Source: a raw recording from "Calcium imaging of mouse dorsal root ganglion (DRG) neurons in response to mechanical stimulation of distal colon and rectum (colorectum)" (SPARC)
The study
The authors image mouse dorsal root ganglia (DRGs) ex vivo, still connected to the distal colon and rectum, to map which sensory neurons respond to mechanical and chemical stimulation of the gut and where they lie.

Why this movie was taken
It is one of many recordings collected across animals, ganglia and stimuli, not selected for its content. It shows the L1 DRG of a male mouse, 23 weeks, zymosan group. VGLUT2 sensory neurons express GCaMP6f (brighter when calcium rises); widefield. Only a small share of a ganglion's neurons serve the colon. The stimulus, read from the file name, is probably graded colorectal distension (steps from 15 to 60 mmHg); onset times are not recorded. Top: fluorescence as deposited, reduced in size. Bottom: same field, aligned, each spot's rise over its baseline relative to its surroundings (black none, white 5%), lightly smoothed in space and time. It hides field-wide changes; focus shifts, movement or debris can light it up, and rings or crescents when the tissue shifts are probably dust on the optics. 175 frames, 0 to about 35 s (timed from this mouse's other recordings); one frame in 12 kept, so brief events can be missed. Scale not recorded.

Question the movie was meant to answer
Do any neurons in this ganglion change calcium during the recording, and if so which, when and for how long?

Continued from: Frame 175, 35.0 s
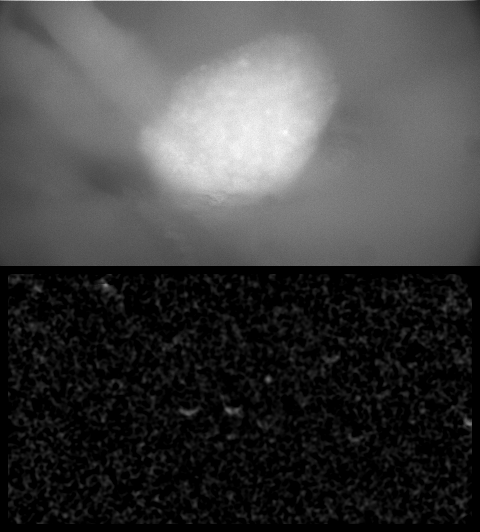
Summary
Sensory neurons in the L1 ganglion carry spikes from peripheral endings, including some in the distal colon, toward the spinal cord. When spikes invade the soma, calcium enters and GCaMP6f brightens; extrusion and buffering then dim it. Here a few somata were active at staggered times, several of them repeatedly, while most stayed quiet. The edge (first) and third somata rose from about 5.0 s and the second from 5.8 s; the fourth followed by 7.6 s and the fifth, after a weaker start at 3.4 s, strongly by 8.9 s. The second burst three times before fading by 16.9 s. The fourth fired again from about 17.2 to 21 s. The fifth stayed high until 31 to 32 s and was still above its starting level at 35.0 s. The third resumed near 24.7 s and fired in waves to the end. A neuron near the opposite flank gave short bursts around 22 to 23.5 s and 28 to 30 s.

The ganglion itself was displaced four times, at about 5.5, 12.0, 18.5 and 25.0 s, each for about 5 s and each time further. That matches four graded pressure steps, as used in a similar preparation (PMC6513768), so the movement probably shows when the gut was stretched. None of the strong responders followed those steps.

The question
Yes: six neurons changed calcium convincingly, five strongly and the opposite-flank cell briefly; a weak sixth signal in the nerve half, near 3.8 to 5 and 11 to 13.5 s, is probable. The fourth soma was active near 9 and 18 s, and the third near 5 to 10 s and from 24.7 s. Their bouts lasted about 3 to 7 s, and the third's second bout at least 10 s. The second lasted about 11 s and the fifth at least 23 s; the flank bursts each lasted under about 1.5 s. The frame at 14.7 s shows the second and fifth together, 18.7 s the fourth firing again, 29.8 s the fifth, third and flank cells, and 35.0 s the third. The movie answers which and when clearly and durations fairly well. The link to distension rests on inferred step times, and most onsets and endings do not match them.

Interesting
1. The tissue may supply the missing stimulus clock. Two other distension recordings of this ganglion show the same growing displacements about 6.5 s apart, and a mucosal shear recording does not. I am fairly confident they mark pressure steps. A synchronised pressure trace would test it and show whether stretch leads the visible movement.

2. Much of the activity may be spontaneous. The fourth soma burst once in mid-hold and once between steps, and the second burst between steps; in another distension recording with the same displacements, the edge, second, third and fifth somata gave no clear response, and the fourth only faded at the start. The fourth also fired during shear. Confidence is moderate, since these cells could serve other organs or be sensitised in this zymosan-group mouse. A long unstimulated baseline, repeated after silencing the nerve, would separate intrinsic firing from afferent drive.

3. The opposite-flank neuron fired only late in the third and fourth displacements, and its place also brightened during the largest displacement of another distension recording. It might be a high-threshold afferent. Confidence is low, because movement contaminates that second recording and the cell was active in others. Repeated steps to 45 and 60 mmHg with motion-corrected traces from every frame would test it.

